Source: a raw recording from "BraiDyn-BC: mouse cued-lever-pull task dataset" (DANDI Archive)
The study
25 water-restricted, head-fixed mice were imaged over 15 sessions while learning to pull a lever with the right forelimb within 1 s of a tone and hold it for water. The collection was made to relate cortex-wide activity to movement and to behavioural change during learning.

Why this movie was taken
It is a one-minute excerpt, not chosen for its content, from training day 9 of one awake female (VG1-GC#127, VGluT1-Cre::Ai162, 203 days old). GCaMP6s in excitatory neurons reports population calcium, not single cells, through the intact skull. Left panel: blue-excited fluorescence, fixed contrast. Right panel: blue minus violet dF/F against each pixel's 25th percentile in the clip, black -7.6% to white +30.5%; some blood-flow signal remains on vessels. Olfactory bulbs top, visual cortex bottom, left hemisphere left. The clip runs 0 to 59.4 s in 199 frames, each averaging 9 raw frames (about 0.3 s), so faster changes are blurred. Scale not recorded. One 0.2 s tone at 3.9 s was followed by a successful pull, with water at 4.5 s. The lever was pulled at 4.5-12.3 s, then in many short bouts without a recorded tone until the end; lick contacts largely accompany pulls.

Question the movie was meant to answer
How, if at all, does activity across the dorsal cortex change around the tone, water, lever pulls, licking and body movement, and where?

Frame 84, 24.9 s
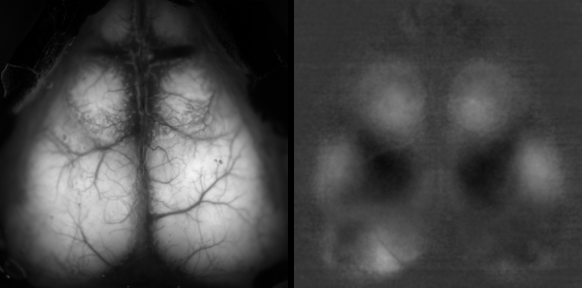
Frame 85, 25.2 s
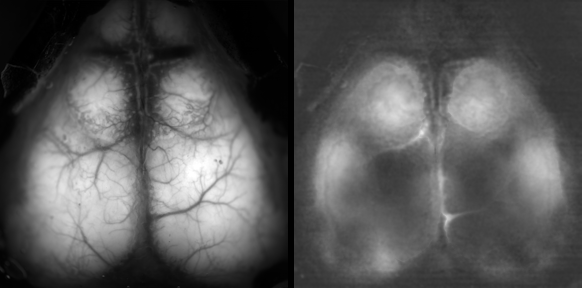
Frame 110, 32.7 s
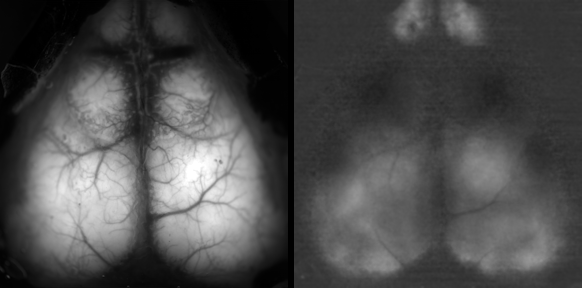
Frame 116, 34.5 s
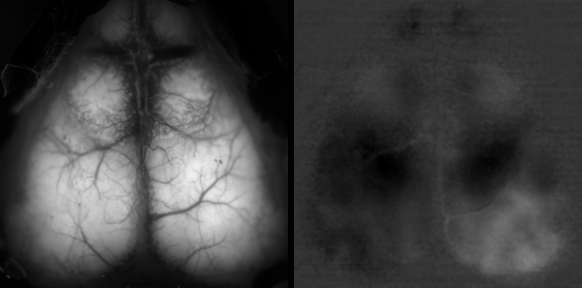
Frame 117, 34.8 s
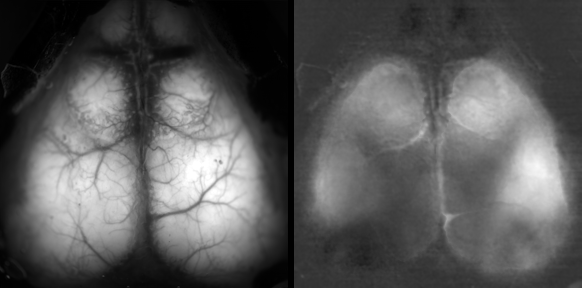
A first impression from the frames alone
Very large, one-frame, bilateral frontal-lateral discharges: natural whisker/face network bursts or interictal-like events. Seen: at 21.6-21.9, 24.9-25.2, 34.8, 39.0 and 55.2 s the same two pairs of areas jump together. At 55.2 s both lateral patches and the left frontal core pass the +30.5% display limit in one 0.3 s frame, and the frontal signal is back to about 10% by 55.8 s. The notes report almost no implied violet change and no image shift at the rise. The time course suits one short synchronous discharge followed by indicator decay, rather than activity sustained through a bout. Each event lies close to a recorded lick or pull onset, but most bouts begin without one. Established: whisker motor and whisker somatosensory cortex are strongly connected, and some GCaMP6 lines show brief, large, widespread epileptiform events (PMC5604087, cited in the notes). Inference: either a whisk or twitch that opens some movements, or a hypersynchronous event that itself triggers or accompanies a twitch. The movie cannot separate these.

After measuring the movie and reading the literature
Brief paired whisker-area flashes, probably ordinary face movement
In one mouse, areas of cortex that probably move and feel the whiskers repeatedly flash together for under a second, usually around the start of a lever pull; this is probably a quick face or whisker movement, although a mild seizure-like discharge cannot be ruled out because no face recording was available here.

What cannot be tested comes first: these files hold no whisker or face trace, no field potential and no 30 Hz frames. The cause of the flashes is inferred.

The flashes themselves are real. In 5 of 5 listed events two medial frontal discs and two far lateral patches brighten together; from position these are probably whisker/face motor and barrel cortex. At 55.2 s the linearised blue panel reaches 28-36%, with at most 0.2 px of image shift and no repeated frame. They last 0.65-1 s, and two rise over two frames, so 'one-frame' is too strong. A blood-flow component of 4-6% accompanies the 35.1 s event but is smaller than the rise. Frame averaging blurs timing but cannot create the pairing.

The pattern recurs in 2 of 5 other movies, both of the same mouse, from training day 1 onward. Two other mice have no matching map, though mouse #48 has one brief rise in the same four regions at 37.2 s, when it pulled. Those regions were drawn for #127, and one minute per clip is little.

I favour a whisk, facial twitch or whisker contact. With automatic detection, 8 of 11 sharp events in this mouse lie at a pull onset (chance 2.3) and 7 of 11 at a lick-bout onset (chance 1.8); the two clips that did not suggest the idea agree, more weakly for pulls (3 of 5). Side weighting varies, and whenever the lateral areas differ clearly the frontal areas lean the same way (5 of 5), as expected if whisker input spreads from sensory to motor cortex, a route seen after whisker deflection in PMC8285666. Equally brief transients in visual cortex show that brevity and size alone are not pathological.

Several measurements go against this. The five main events are alike (r 0.78-0.90) and nearly symmetric. Brief barrel-area peaks leave a gap between about 9 and 15-20%, as a separate class would, although the four-region minimum is nearly continuous. Most pull and lick onsets have no flash, and the load sensor shows no large jerk. A discharge that causes a twitch would also line up with movement, so timing cannot exclude it.

The nearest paper, PMC5604087, describes large, brief, bilateral anterior-lateral events in other GCaMP6 lines, without obvious behavioural signs. The source paper says its animals show no such activity, citing a figure I could not see. What is left as new is small: one mouse of this line with such flashes around pulls. It deserves a check at 30 Hz beside its face video.

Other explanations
Interictal-like discharge as in PMC5604087 (about 20%). For: large, brief, bilateral, anterior-lateral; 5 events per minute (0.08 Hz), just under the published 0.1-0.5 Hz; the five main maps are similar (r 0.78-0.90) and near symmetric (lateral index within 0.17 in 5 of 5); even the most side-weighted events raise the weaker lateral side by 13-14%; brief peaks in barrel cortex pooled over three clips leave a gap (11 at 20-43%, one at 15%, the rest below 9.5%), like the published cluster. Against: side weighting varies between sessions; events sit at pull and lick onsets whereas published ones had no obvious behavioural sign, though a discharge could itself cause a twitch, so timing does not exclude it; the four-ROI minimum is nearly continuous (9.8, 13.7, 15.5, 16.5, 17.6, 21.7, 23.2, 23.4, 25.6, 25.6, 29.6, 34.8). The amplitude-width test is therefore mixed.
Lick or pull command itself (about 6%). Against: eight comparison bouts in this clip lack the pattern (r at most 0.52).
Tone response (about 1%): no tone near the five main events; the day-1 12.0 s event follows a missed tone at 11.7 s, so one related event may be one.
Motion, blood flow, display or frame artefact (about 3%). Against: visible in linearised blue, shift at most 0.2 px, no repeated frames. Projection: none was used. Averaging of 9 frames could hide sequence and lower or widen peaks but cannot create paired areas. The one-minute excerpt and clip-wide 25th-percentile baseline affect rate and size, not the one-frame jumps.

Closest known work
Nearest: PMC5604087 (opened). Same: size, brevity, bilateral anterior-lateral place, approximate rate. Differs: mostly Emx1-Cre;Ai93; Ai162 is not in the incidence table read (Slc17a7-Cre;Camk2a;Ai93 1/5, Slc17a7-Cre;Ai95 0/7); no obvious behavioural sign. Left as new: only that one VGluT1-Cre::Ai162 mouse shows brief frontal-lateral events of this size around pull onsets.
PMC8285666 (opened, passages): whisker deflection activates wS1, then wS2, wM1, wM2. Same areas; differs in imposed stimulus, left hemisphere, different indicator.
PMC13326863 (opened, passages): spontaneous whisking bouts of a few hundred ms occur with whole-body twitches; auditory cortex imaged.
PMC12307678 (opened): source, reports no aberrant events.
PMC10860602 and PMC5798595 (not opened, abstracts): inputs to barrel cortex during whisking; whisker movements evoked from many dorsal sites.

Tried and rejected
Display clipping as the source of the size: rejected. Image motion and repeated frames: rejected. Amplitude-width separation: inconclusive, a gap in one ROI and a near-continuous series in the four-ROI minimum. My first pooled timing test used hand-chosen events and placed two day-8 rises about 0.9 s early; replaced by automatic detection. I withdraw two statements from my first draft: that some events are one-sided (they are side-weighted), and that every main event precedes a pull (55.2 s is in the same frame as its pull). Mouse #105 has lateral transients of about 17-20% at single sites at rest, but no matching pattern. Load sensor: no rise, 2 s bins too coarse to test a brief twitch. Four literature searches for aberrant activity or the Ai162 reporter-line paper found no Ai162 test in this collection. A check failed on a missing module.

